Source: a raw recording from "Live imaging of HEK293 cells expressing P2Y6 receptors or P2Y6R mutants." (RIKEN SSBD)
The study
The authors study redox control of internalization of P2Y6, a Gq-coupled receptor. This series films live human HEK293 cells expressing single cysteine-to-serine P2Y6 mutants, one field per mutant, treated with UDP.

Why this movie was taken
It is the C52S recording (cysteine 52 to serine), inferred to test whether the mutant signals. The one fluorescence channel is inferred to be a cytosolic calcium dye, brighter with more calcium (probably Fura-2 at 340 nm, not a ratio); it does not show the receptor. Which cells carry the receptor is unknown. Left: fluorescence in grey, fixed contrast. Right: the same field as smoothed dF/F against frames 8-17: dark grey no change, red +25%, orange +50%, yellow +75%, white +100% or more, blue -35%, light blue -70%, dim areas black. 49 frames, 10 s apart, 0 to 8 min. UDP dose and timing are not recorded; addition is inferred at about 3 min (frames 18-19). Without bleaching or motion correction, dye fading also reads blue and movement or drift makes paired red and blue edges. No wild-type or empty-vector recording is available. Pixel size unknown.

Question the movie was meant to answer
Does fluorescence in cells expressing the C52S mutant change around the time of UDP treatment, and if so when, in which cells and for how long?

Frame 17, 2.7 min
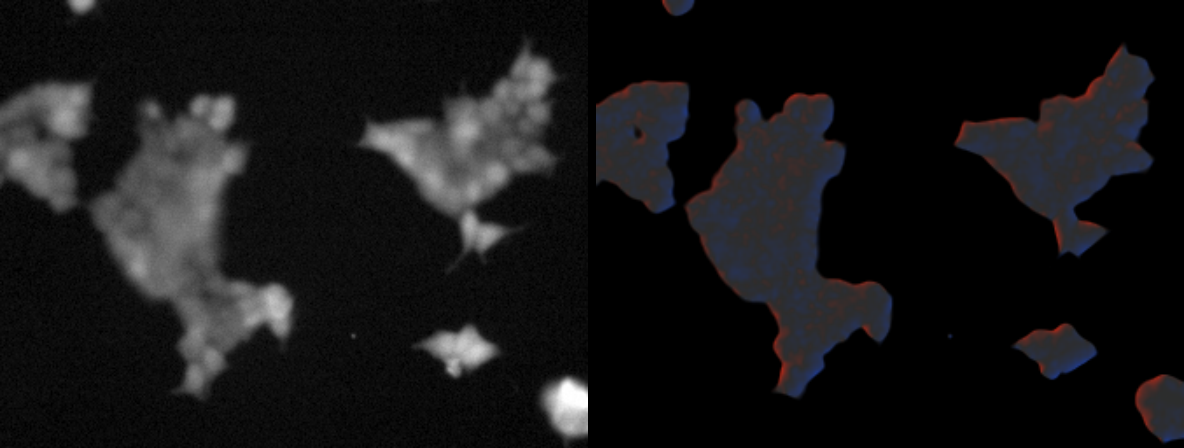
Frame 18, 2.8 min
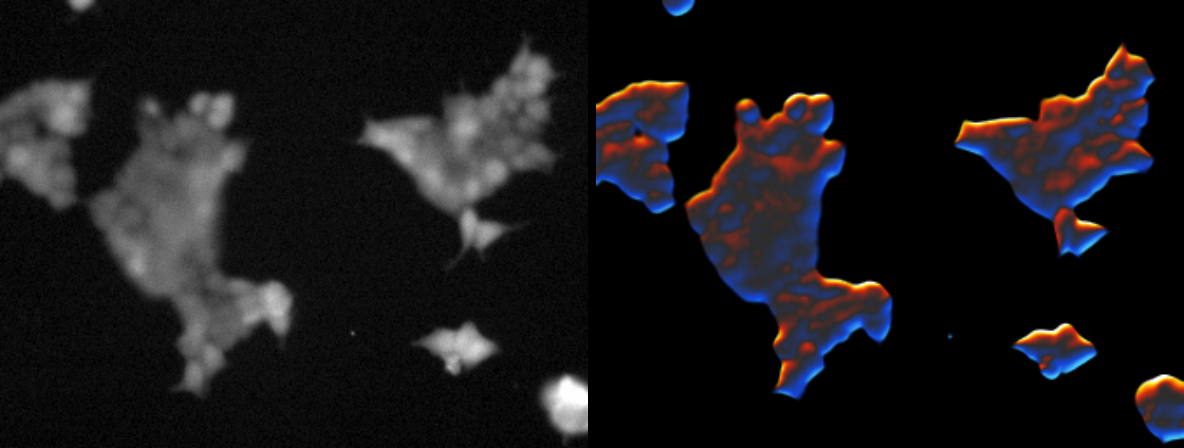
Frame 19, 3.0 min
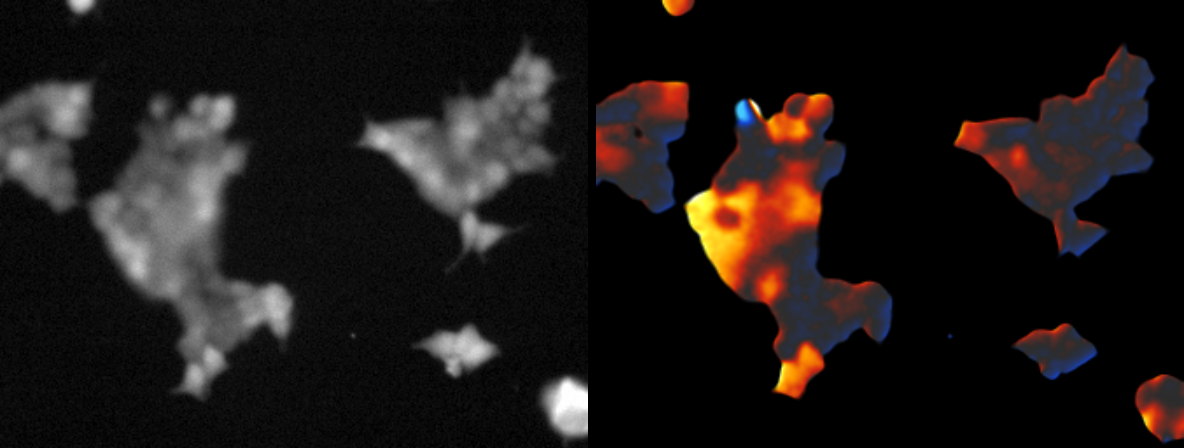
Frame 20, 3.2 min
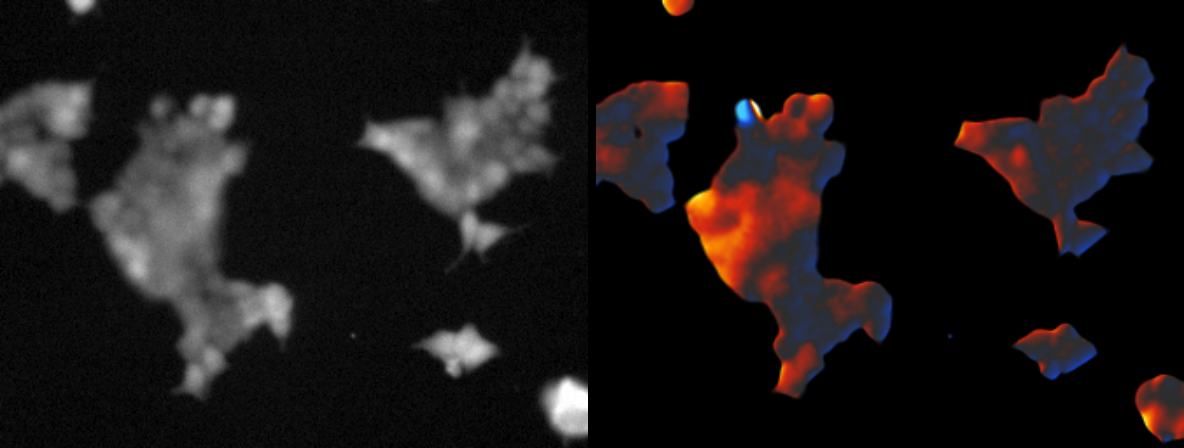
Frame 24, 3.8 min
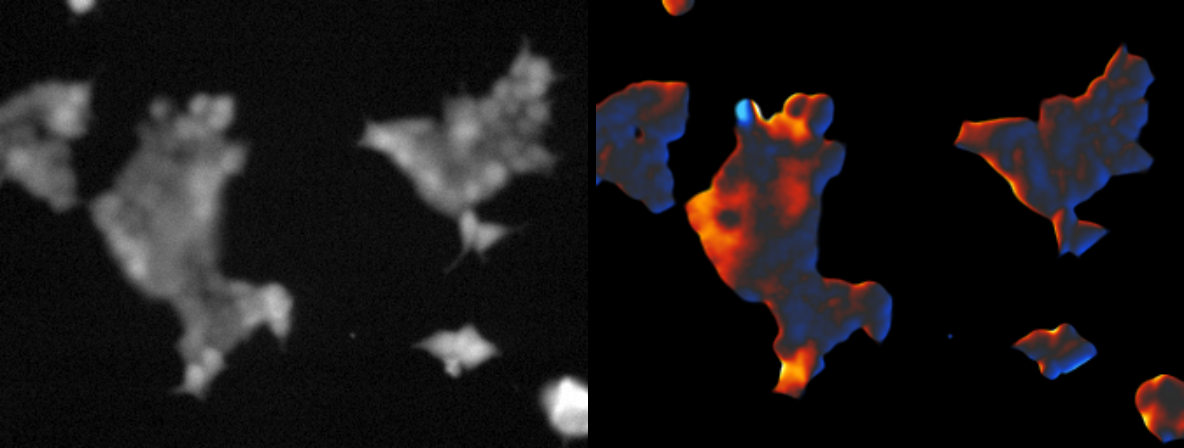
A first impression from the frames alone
Calcium oscillations start in step across the island, then lose synchrony. Seen: separated cell groups are all high at 3.0 min, low at 3.2 min, high at 3.3 min and lower at 3.5 min. By 3.7 min the notes record the tip high while the upper margin and lower tail are low, and later neighbours alternate. The notes stress opposite phases and do not treat the initial synchrony separately. Inference: one bath stimulus may reset independent IP3/calcium oscillators with similar first periods, which then drift apart at their own rates. If the cells were well coupled, they should stay in step. The shared early alternation lies at the 10 s sampling limit, so aliasing or a brief frame-to-frame illumination or focus change at addition must be excluded. Non-responders show no matching alternation, which argues against the latter.

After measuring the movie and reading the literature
Cells pulse together at first, then drift apart
When UDP is inferred to have been added, 8 of 9 oscillating sites in one island of cells shared the same first dip and second peak of fluorescence, then slipped out of step within about 20-90 seconds, as expected for cells that start together and then keep slightly different rhythms.

Gq-coupled receptors can make cells release calcium in repeated spikes. Do cells of one island spike together at first and then lose step?

Here they do. After an image jolt at frame 18 that probably marks addition, sites in the large C52S island rise at frame 19, fall at 20 and rise at 21. Among 17 patches that stepped up, 10 rebounded, all at frame 21; 6 did not rebound and 1 kept rising. Picking sites by later oscillation only, 8 of 9 share the sequence. Pair correlation falls from 0.97 to 0.35 to -0.24 in successive windows while the swings remain large. Silent cells alternate about forty times less and background is flat, so lamp, focus and exposure are excluded.

Could the processing create it? The dF/F display did not: the effect is in the grey export, registered or not. The 10 s sampling did not make the swings, but limits their meaning: the beat is at the Nyquist limit, and 22.7 s and 17.9 s rhythms look alike. Patches average over parts of cells, so sites are not a cell count.

The interpretation is partly supported. Nothing oscillated beforehand, so this is a common start, not a reset. Independent oscillators with the measured periods predict 78% of cells in the early sequence and early correlation 0.93, then dispersal. The data are slightly tighter, so weak coupling is not excluded; nearby pairs also stay more alike later (0.42 against 0.01), though some may be one cell sampled twice. Against strong coupling, sites over 60 px apart are aligned early as well as near ones (0.92 against 0.95) and uncorrelated later. The prediction that slower cells slip earlier is weak (rho -0.57, p 0.087). Coupling, true period and cause were not tested and cannot be here.

Repetition is limited: clear in C148S, though mostly adjacent sites, and in one C119S island; not convincing in C77S and untestable in C46S. A shared first interval per field is driven by C52S alone. One field per mutant and no wild type mean nothing can be assigned to C52S.

The source paper could not be read. The nearest paper opened, PMC12373179, describes an immediate spike at agonist onset followed by cell-specific intervals in HEK293. P2Y6 drives regular oscillations in HeLa cells, and MDCK neighbours oscillate independently. What remains new is a small measured example of expected behaviour.

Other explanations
1. Illumination, focus or exposure alternation (<0.01): non-responders and background flat; sites later differ in phase.
2. Motion or registration (<0.02): present unregistered.
3. Early coupling, gap-junction or paracrine, that later fails (about 0.12). For: observed early agreement slightly exceeds the measured-period simulation; near pairs stay more alike (0.42 v 0.01; right and left tail 0.90), though possibly one cell twice. Against: far sites separated by silent cells are as well aligned early (0.92 beyond 60 px v 0.95 near); adjacent upper-margin sites at 13 px later oppose (-0.19). Not tested pharmacologically.
4. Aliasing as a major contributor (about 0.10). The swings are real, but 22.7 s and about 17.9 s oscillators give the same simulated result, so period is ambiguous.
5. C52S-specific effect: untestable; one field per mutant, no wild type. C52S does have the most 20 s rebounders (10 of 17 patches, against 2/36, 6/29, 0/35 and 3/23), but this is one field.

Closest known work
Nearest opened: PMC12373179 (opened), HEK293 with carbachol. Stimulus onset triggers an immediate spike, then cell-specific, random interspike intervals (54-188 s in examples). Same: common start, then individual spiking. Differs: muscarinic receptor, longer intervals, no between-cell phase analysis in the passages read. Left as new: only a measured early agreement and its loss in P2Y6-mutant cells.
PMC11817550 (opened): P2Y6 in HeLa, Fura-2, AquaCosmos; regular ligand-independent oscillations on soft substrate, rapid transient with agonist. Synchrony not treated in passages read.
PMC12341962 (opened): STIM1/2-knockout HEK293 with carbachol; varied single-cell oscillations.
PMC13244296 (opened): MDCK neighbours oscillate asynchronously, unstimulated.
PMC12366724 and PMC4873241 (abstracts only): connectivity changes collective calcium dynamics under ATP or histamine.

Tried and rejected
Flicker, duplicate frames, drift and registration as causes. A late re-synchrony at f39-46 (0.59, 0.44) did not hold with other sites and windows (0.37, -0.16, 0.12 over f38-46). Non-responder pair correlations reach 0.55-0.59 in some windows, but at rms 0.010, i.e. shared noise. Automatic sites (101,63) and (219,95) rise without oscillating and look like edge or movement changes. A field-specific first interval did not survive removal of C52S. First registration script failed, rerun as a check.

